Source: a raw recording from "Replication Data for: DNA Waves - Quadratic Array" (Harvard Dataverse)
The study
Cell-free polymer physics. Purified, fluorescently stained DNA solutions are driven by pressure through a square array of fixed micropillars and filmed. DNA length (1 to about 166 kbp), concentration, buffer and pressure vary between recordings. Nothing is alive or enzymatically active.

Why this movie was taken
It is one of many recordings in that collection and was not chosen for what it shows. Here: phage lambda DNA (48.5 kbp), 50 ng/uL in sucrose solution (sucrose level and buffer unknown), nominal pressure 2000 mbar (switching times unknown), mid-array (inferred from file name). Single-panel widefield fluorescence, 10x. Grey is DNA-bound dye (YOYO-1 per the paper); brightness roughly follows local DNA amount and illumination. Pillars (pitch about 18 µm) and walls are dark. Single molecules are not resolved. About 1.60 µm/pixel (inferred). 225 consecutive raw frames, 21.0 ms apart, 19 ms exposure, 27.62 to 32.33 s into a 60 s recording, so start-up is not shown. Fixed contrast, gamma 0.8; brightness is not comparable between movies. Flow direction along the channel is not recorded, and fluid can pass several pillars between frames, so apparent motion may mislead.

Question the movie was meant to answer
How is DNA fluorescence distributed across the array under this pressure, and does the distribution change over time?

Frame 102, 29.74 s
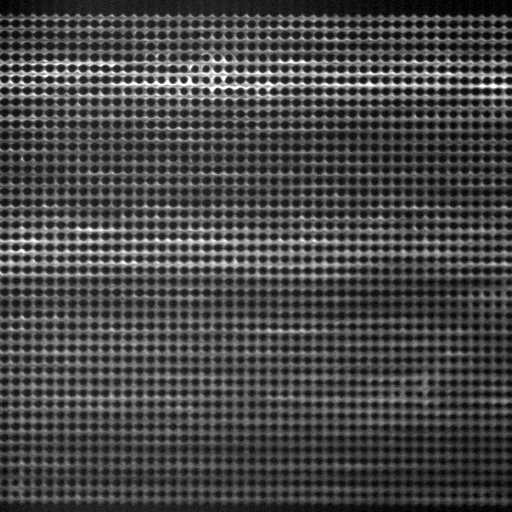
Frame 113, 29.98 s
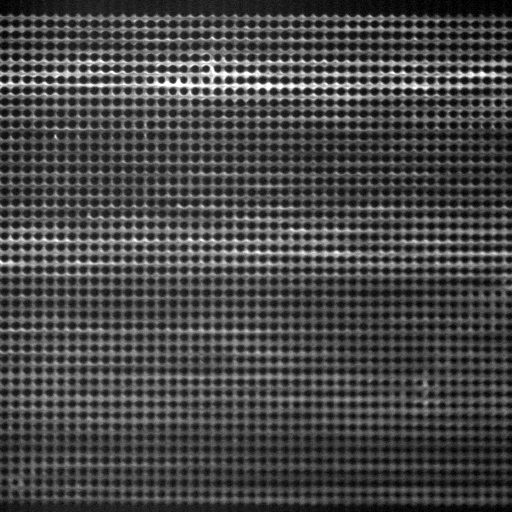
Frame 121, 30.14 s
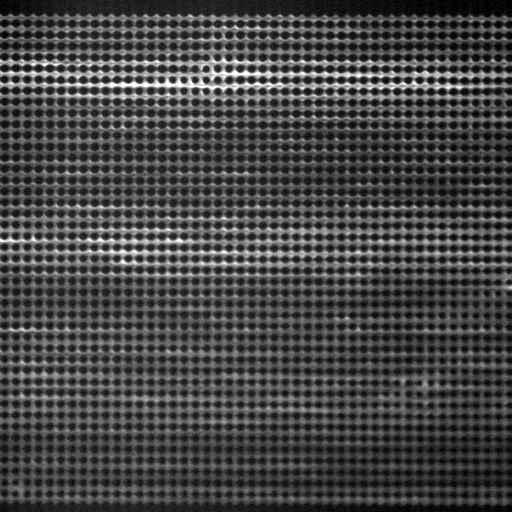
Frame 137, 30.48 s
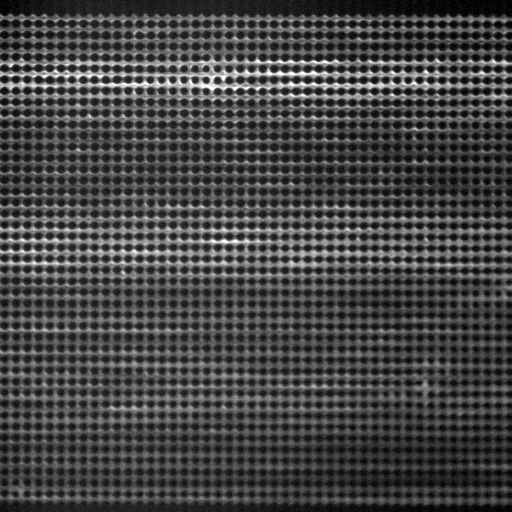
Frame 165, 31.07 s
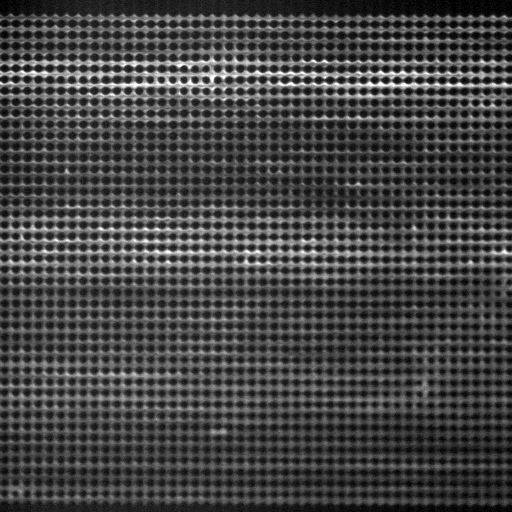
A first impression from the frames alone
DNA held around several posts slides off together as one streak. Seen: near 30.44 s DNA outlines about four posts while creeping, and by 30.48 s it runs as a smooth streak on the same row. A similar change occurs at 27.83-27.87 s. The streak is much longer than one lambda contour, so many molecules leave together. Known: in other square arrays DNA gathers in elastic vortices between posts and is shed (PMC10893274). Inference: this may be vortex shedding in a solution probably below overlap concentration, though simple hooking and unhooking or sheltered fluid could look alike.

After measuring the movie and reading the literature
DNA packet creeps past posts, then streaks away
In one measured event, a packet of many DNA molecules crept along four to five posts, then moved into the open lane and sped off as a streak of about the same total brightness, but elsewhere in the movie the opposite change was seen more often.

The claim that this is vortex shedding could not be tested where it matters, because no recirculation can be seen at 21 ms and 1.6 um per pixel, and the indirect tests came out against it or neutral. What survives is one well-measured event.

In one lane near the upstream (right) side, frames 133-135 show bright DNA hugging the lower rims of four to five posts, its front standing still at one gap. The front then creeps one post per frame, and from frame 137 the light lies in the middle of the lane and runs downstream at about 2 mm/s. Packet light stays between about 7,400 and 8,500 units over frames 133-139 while the share in the gaps falls from 0.58 to 0.28, and other thresholds agree. This looks like one packet changing place, not a second streak arriving. Allowing for blur it is longer than a lambda contour, so many molecules are involved. The change takes about five frames and starts at the leading edge, so the DNA does not leave all at once. A second event, frames 10-18, looks alike, but its budget cannot be isolated. So the count is one measured event and one seen by eye; no other movies were available.

Across the movie slow packets are scalloped and faster ones smooth, in 31 of 32 lanes (rho -0.30). Release, however, is not the favoured direction. Of 233 tracked packets, 8 left the gaps and sped up while 26 did the reverse. The tracker missed event 1 and loses long streaks, so it may undercount releases, but it does show that the exchange runs both ways. Gap brightness has almost no slow-rise, fast-fall asymmetry (1001 against 977), pooled lane light does not increase after release, and the event-1 packet drifted in from upstream as slow, post-hugging material.

The best description is therefore two-way exchange between sheltered slow fluid and a fast lane. Shear alone could give this; vortices, collective hooking or an often-occupied gap just upstream may contribute. These causes are inference.

Raw consecutive frames were used, so frame averaging or excerpting did not create the sequence. The 19 ms exposure can smear a packet across a post and exaggerate the outlines, and widefield projection hides depth; neither explains a front still for three frames.

The nearest paper opened, PMC10893274, reports DNA accumulation and shedding in gap vortices of quadratic arrays at about four times overlap. Only the lower concentration and sucrose would be new, and the buffer is unknown. The associated paper could not be opened.

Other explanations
1. Passive shear and streamline crossing, with sheltered slow fluid exchanged with the fast core and no vortex. For: predicts the speed-scallop relation, exchange in both directions and no sawtooth. Against: does not by itself explain a front standing still for 3 frames. About 45%; it is one mechanism under the best description. 
2. Hooking and unhooking on posts. For: DNA outlines posts, short holds. Against: packet longer than one contour and spread over 4-5 posts; entangled collective hooking remains open. About 12%. 
3. Local defect or sticky post as trigger: the gap at x about 482 in this lane holds DNA in 6% of 4-frame windows, close to the 99th percentile of all sites (6.8%), most sites in that lane near 0. But event 1's front stands at x=436. About 15%, may act together with the others. 
4. Exposure blur or lattice aliasing alone: one pitch per 19 ms frame would itself draw a scalloped trace, so the outlines in frames 136-137 are probably exaggerated. It also contributes to the movie-wide speed-scallop relation. It does not explain the standing front in 133-135. About 5%. 
5. A separate fast streak arriving from upstream: disfavoured by matched brightness and continuous edges. About 5%.

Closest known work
Nearest: PMC10893274 (passages read): lambda DNA in a quadratic array; 'periodic cycles of accumulation and shedding of DNA mass are observed in each of the two vortices formed in the pillar gaps' (text cites Fig. 8G, Movie S2). Same: DNA, dye, array symmetry, gap-then-release sequence. Differs: 400 ug/mL (C/C* about 4) in 5x TE and 100x polarisation imaging; here 50 ug/mL in sucrose and vortices unresolved. Left as new: at most the condition, and one packet budget. 
PMC10603618 (passages read): triangular pillars; abrupt accumulation of DNA in vortices, which vanish just before a wave. Differs: pillar shape, 36 um pitch. 
PMC9611613 (passages read): DLD arrays; concentration fluctuations along the stream, and speculation on transient groups of molecules. Differs: no gap-by-gap release. 
PMC5018825 and PMC9709659: search hits only, not opened.

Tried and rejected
Measurements that went against a release reading: 
(a) Automatic tracking of all lanes, 233 packets of at least 6 frames at threshold 0.7: gap share fell >0.1 in 14, rose in 41; fall plus speed-up 8, rise plus slowing 26. At threshold 1.2, 131 packets: 9 against 23; 7 against 18. Requiring brightness CV <0.1: 3 against 4, and 1 against 7. Linking backwards gave the same counts. Mean gap-share change +0.030 +/- 0.006. Limits: no track was printed for event 1, so the tracker missed the known case, and it drops packets that lengthen beyond 12 pitches or merge, which disfavours releases. So it shows that reversals are common, not that release is rare. 
(b) Hold-release against time-reversed: 1001 to 977 for the upper side of the lane, 758 to 694 for the lower; gap skewness 0.015 +/- 0.006. 
(c) Pooled hold-release averages, 446 events: lane total does not rise. 
(d) Event-2 budget not isolable. 
(e) Half-maximum packet tracking jumped between peaks, not used. 
(f) Side asymmetry varies with lane-to-pixel rounding, no claim. 
One visible gap load, x=482 frames 5-10: 20, 26, 38, 52, 64, 34, then 8, is a single case. One tracking script failed on syntax. Hooking-literature searches returned nothing relevant.

